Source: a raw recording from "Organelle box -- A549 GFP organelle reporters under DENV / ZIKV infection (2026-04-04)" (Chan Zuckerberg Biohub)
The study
Live A549 human lung adenocarcinoma cells, each well carrying one GFP-tagged organelle marker, were imaged in 3D every 6 h on a spinning-disk confocal, either uninfected or infected with Dengue or Zika virus, generally one well per condition.

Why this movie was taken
It is one of nine fields of the uninfected control (well D4) for the PEX3 line, for comparison with Dengue (D5) and Zika (D6) wells. It was not chosen for what it shows and may be uneventful. Left: GFP-tagged PEX3, a peroxisome marker, as the archive's maximum projection, which may not span the cells' whole depth; gamma 0.7, fixed contrast, bright parts can saturate. Right: one plane of label-free phase reconstructed from brightfield, same field. Scale 0.352 µm per pixel. Five frames, at 0, 6, 12, 18 and 24 h after the first; filming began a few hours after virus was added to the infected wells. Cells can move, divide or detach unseen between frames. Bleaching, drift and focus are uncorrected. Predicted nucleus and membrane channels are not shown. Fields of one well may overlap and are not independent replicates.

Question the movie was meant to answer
Without virus, how do the peroxisome signal and the cells' number, shape and arrangement compare between time points over 24 h?

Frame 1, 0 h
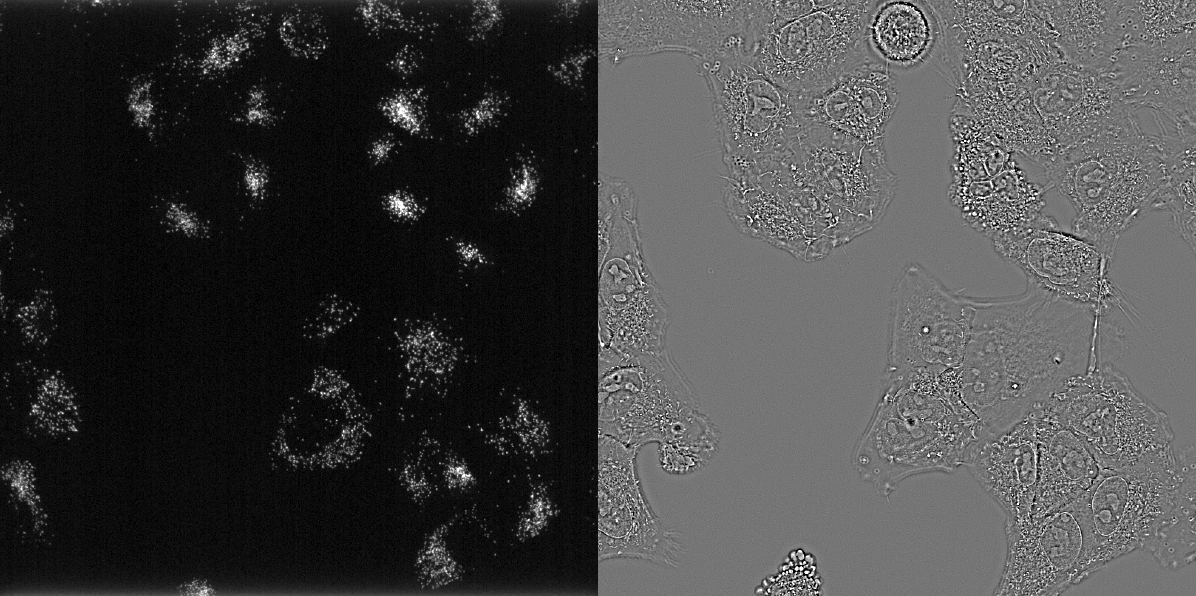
A549 cells are an epithelial-like line derived from lung adenocarcinoma, and here they carry GFP on PEX3, a peroxisomal membrane protein that docks PEX19 so that other membrane proteins can be inserted. Peroxisomes break down very-long-chain fatty acids, make ether lipids, handle hydrogen peroxide, and host antiviral MAVS signalling. In other work, flavivirus capsid proteins bind PEX19 and reduce peroxisome number, although the loss may not depend on that binding [PMC8874546], so this uninfected well shows how much the organelles and cells vary without virus.

At the start, the cells form flat, cohesive islands with thin spread margins, leaving about a third of the field free to grow or migrate into. PEX3 marks many separate puncta, as expected for individual peroxisomes. Some cells gather them into a dense cluster, probably around the microtubule-organising centre, while others spread them widely; in the lower island they ring what looks like a pair of nuclei in one cell. Clustered cells look brighter partly because their puncta overlap in projection.

A rounded cell at the upper islands keeps scattered puncta and may be entering division, though a detaching cell could look similar. A rough, granular cell at the lower edge may be dying. On the right, the upper and lower islands already touch through a thin margin; the strand running across that contact is perhaps a retraction fibre.

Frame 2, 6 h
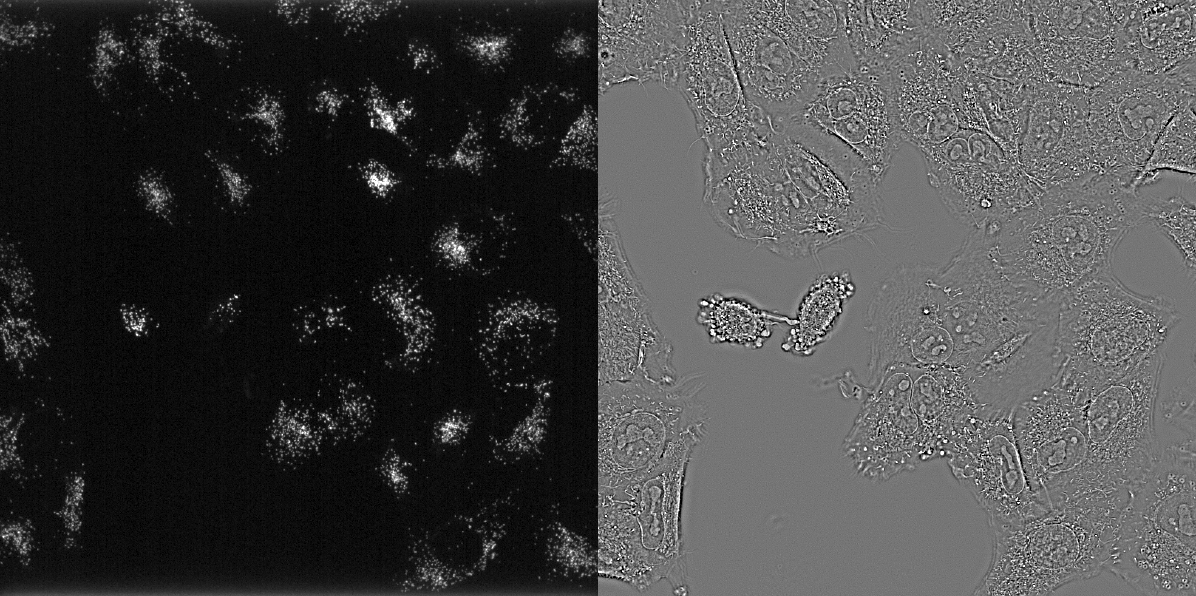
The islands are joining without virus. Upper-island cells have spread across most of the gap that separated them, and on the right a thin margin contact between upper and lower islands has become a broad sheet of cells, so free space falls from about a third of the field to a quarter. Migration and spreading probably did most of this, with some division: the rounded cell is gone and flat cells fill its place, which fits mitosis and respreading, though detachment remains possible. The cell that ringed its paired nuclei with peroxisomes still has both nuclei pressed together, but its PEX3 now lies in two connected groups beside them. No clear border separates the nuclei, so this is probably one binucleate cell rearranging its organelles, or sisters already present at the start.

In the open space, two blebbing cells are linked by a thin bridge. They could be sisters late in cytokinesis, or poorly attached, dying cells. One holds a compact PEX3 cluster and the other only a few puncta, with about a third of the signal, either a real difference or puncta outside the projected depth. The rough cell at the lower edge has gone, its fate unseen.

PEX3 remains punctate, with clustered, scattered and perinuclear patterns side by side, so there is no obvious peroxisome loss; this variety is normal here.

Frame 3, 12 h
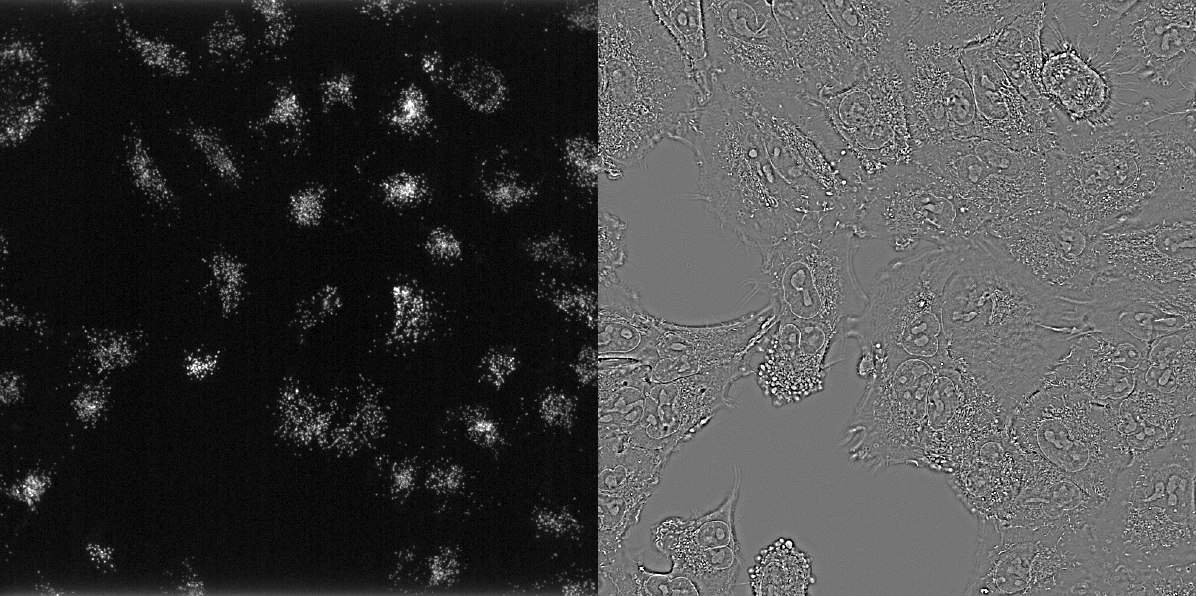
The monolayer keeps closing without virus, and free space falls to roughly an eighth of the field. Cells from the left island and the upper island now meet in a narrow bridge across the open space where the blebbing pair sat, and right-hand cells are packed more tightly. Migration and spreading, plus probable division, would explain this.

At the bridge, a flat cell with one large nucleus lies beside a still-blebbing cell with two smooth nuclei and fewer, brighter PEX3 puncta. They may be the earlier pair reattaching, but their unlike nuclei make simple sisters less certain, and incoming migrants could look the same. Intact nuclei do suggest the blebbing cell is alive. Another two-nucleus cell with a small PEX3 cluster extends a process into the lower gap. A granular, blebbing cell at the lower edge has few visible puncta; it may be poorly attached or dying.

In the upper right, a cell has rounded up among flat neighbours, probably in mitosis. Its peroxisomes spread through the peripheral cytoplasm around a sparser centre. HEK293 and HeLa cells gather them at two spindle poles from metaphase [PMC2633614]; no such pair of clusters shows here, so this cell may be earlier in mitosis, or the projection may hide them.

The widely ringed cell on the right is no longer recognisable; compact groups lie near its place, perhaps after division or crowding. Peroxisomes remain abundant and punctate, so their arrangement changes without obvious loss.

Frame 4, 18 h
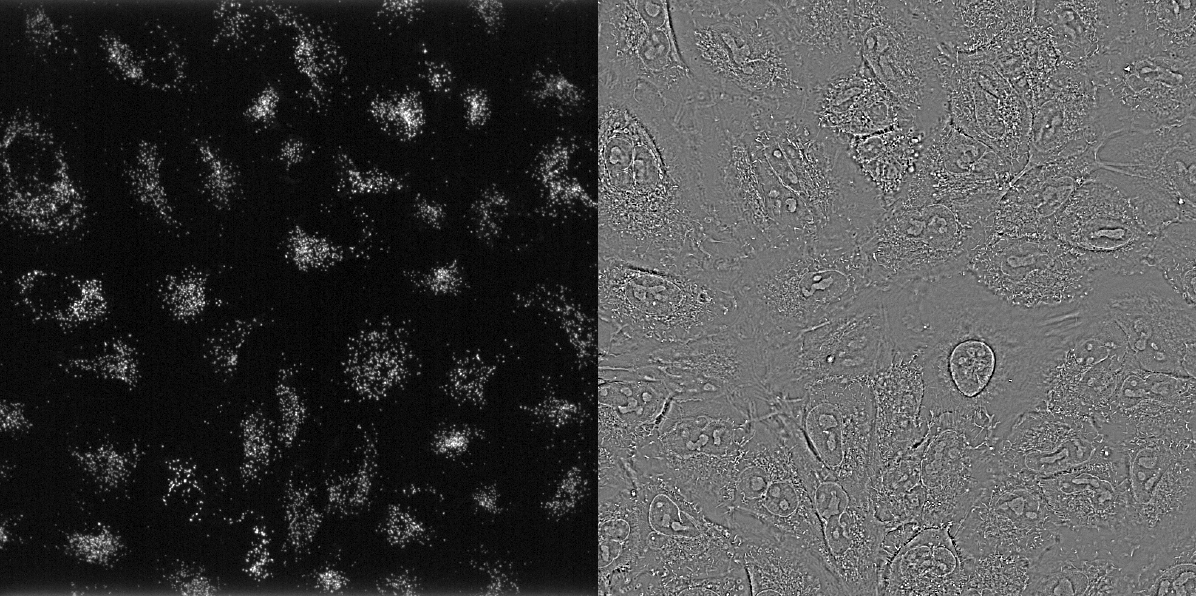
The cells have closed the monolayer: both large open areas are now covered by thin, spread cells. The elongated pair in the upper left stays almost in place, so this is real movement of margins rather than a shifted view. Spreading and migration into free space probably dominate, with division adding cells; total PEX3 signal rises by about a sixth as the gaps fill.

The mitotic-looking cell in the upper right has been replaced by flat cells with compact PEX3 groups, fitting division without proving it. Two neighbouring cells in the upper centre look rough and granular. The upper one is not newly divided: a two-nucleus cell with a single compact PEX3 cluster has kept this place since the start, so its roughness is probably a passing change in adhesion or stress.

A sharply outlined oval body, about 16 by 20 µm, lies within a broad, flat area, with PEX3 puncta over and around it. Its size and inner nucleolus-like bodies favour a prominent nucleus, though a small rounded cell on top remains possible.

Peroxisomes remain abundant and punctate. Two lower-left groups hold fewer, brighter puncta than their neighbours and lie near paired nuclei. They may belong to the two-nucleus cells seen earlier at the bridge and in the lower gap, now respread; otherwise the blebbing cells' fate is unseen.

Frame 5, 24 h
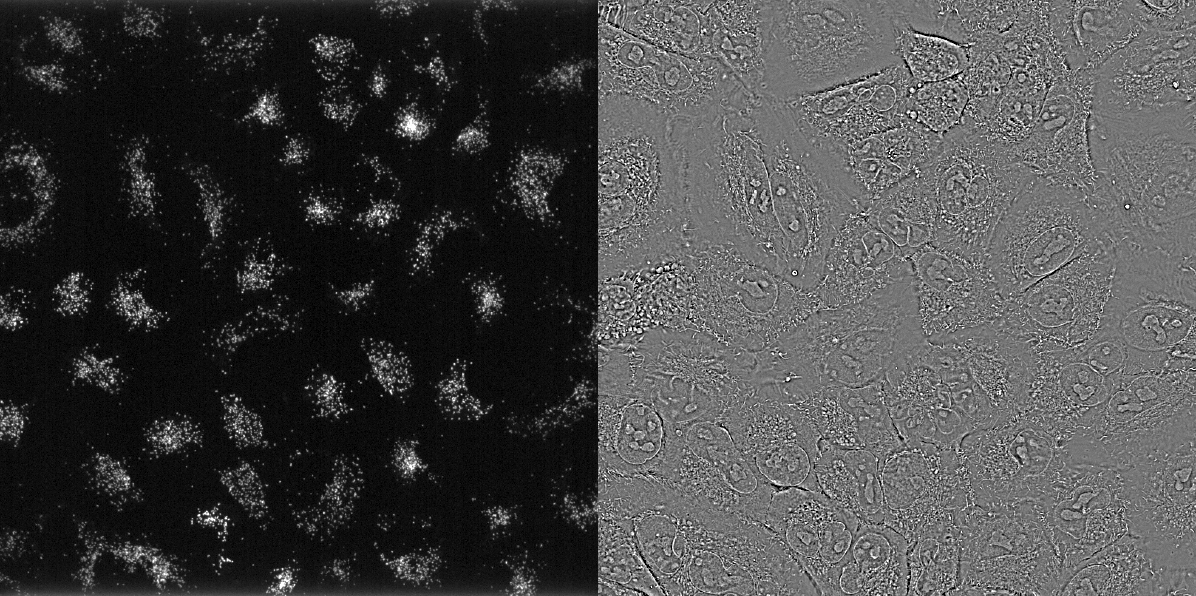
The uninfected cells have moved from closing gaps to packing the sheet: more nuclei lie close together in the lower half, and neighbours meet at tight borders. Continued division plus crowding probably explains this, although migration across the field edge could contribute.

The two rough cells in the upper centre now look flat, with clear nuclei, and PEX3 clusters sit in nearly the same places, so their roughness was reversible rather than lethal. Beside them, two compact, angular cells now share a straight border, each with its own PEX3 group, where one broader group lay before; they are probably a recently divided pair, though no division was seen. At the left edge, a rough, blebbing cell now occupies ground that flat cells held, so such surfaces come and go without virus.

The sharply outlined oval body has gone. Its single broad, scattered PEX3 group is replaced by two smaller groups among crowded cells, which fits division and peroxisome sharing, but cells moving in could look the same.

Of the two sparse, bright PEX3 groups at lower left, one compact group remains clear, beside paired nuclei, probably a lasting difference in that cell. The left-edge cell above the blebbing one keeps its peroxisomes ringed around its nuclei.

Across 24 h, peroxisomes stay abundant and punctate while their arrangement follows cell shape and probable division. Fewer puncta in one cell would therefore be weak evidence of viral loss.

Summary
Uninfected A549 cells close a patchy sheet while keeping their peroxisomes, membrane-bound compartments for lipid and peroxide metabolism that need PEX3 to insert membrane proteins. At 0 h the cells form islands with thin, spread margins, the right-hand ones barely touching, and about a third of the field is free. By 6 h the upper islands have largely joined and the right-hand contact is a broad sheet; by 12 h a narrow bridge of cells crosses the remaining space. At 18 h thin, flat cells cover both large gaps; by 24 h nuclei lie closer together, especially in the lower half. Spreading and migration probably close the gaps. Division probably adds cells: rounded cells at 0 and 12 h are later replaced by flat ones, and a compact pair appears at 24 h, although no division is seen from start to finish.

PEX3 stays in separate puncta throughout. Some cells gather their peroxisomes beside the nucleus, probably along microtubules, while others ring one or two nuclei or scatter them. Whole PEX3 groups shift as cells move, and the field gains groups as it fills.

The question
Partly answered. Free space falls from about 34% of the field at 0 h to 23% at 6 h, 13% at 12 h and none by 18 h. From 0 to 24 h, total PEX3 signal rises by about 47% and PEX3 groups by about 1.5 to 1.9 times (from roughly two dozen to about forty), depending on how groups are split. The gain therefore goes mainly with more cells; signal per group is steady or up to a fifth lower, which clustering, projection depth or bleaching could explain. Two other fields of the same well, which may overlap, also gain signal (18% and 29%) as they fill. Shape changes from spread island edges (0–6 h) to a continuous sheet (18 h) and tighter packing (24 h). Compact, ringed and scattered peroxisomes coexist in every frame. Six-hour gaps hide how many cells divided, arrived or were lost. This gives a baseline for normal variation; it cannot show a viral effect.

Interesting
1. *Unequal linked pair (6 h).* One blebbing cell holds a compact PEX3 cluster, its partner about a third of that signal. This could be unequal peroxisome inheritance, stress, or missed depth. Low confidence, also because a blebbing cell at that site at 12 h has two nuclei. Test: full-depth imaging every few minutes, with chromatin and cell-death markers.

2. *Few, bright puncta in two-nucleus cells (12–24 h).* At the bridge at 12 h, then at lower left, cells hold fewer puncta that peak nearly twice as bright as the field's typical spot, without being clearly larger. They could be unresolved clusters, poor fission, higher PEX3 per peroxisome, PEX3-driven pexophagy, or autofluorescent lysosomes. I am fairly sure of the difference, unsure of its cause or that these are the same cells. Test: PMP70, catalase and LAMP1 staining, and an unlabelled control.

3. *Stationary elongated pair (6–24 h, upper left).* Two cells stay side by side, within about 10 µm, while the sheet closes around them. Their peroxisomes lie on their outer flanks from 6 h and lengthen into streaks from 12 h. They may be sisters with mirrored polarity. I am confident they persist, not that they are sisters. Test: lineage tracking, with centrosome and microtubule labels, then brief nocodazole.

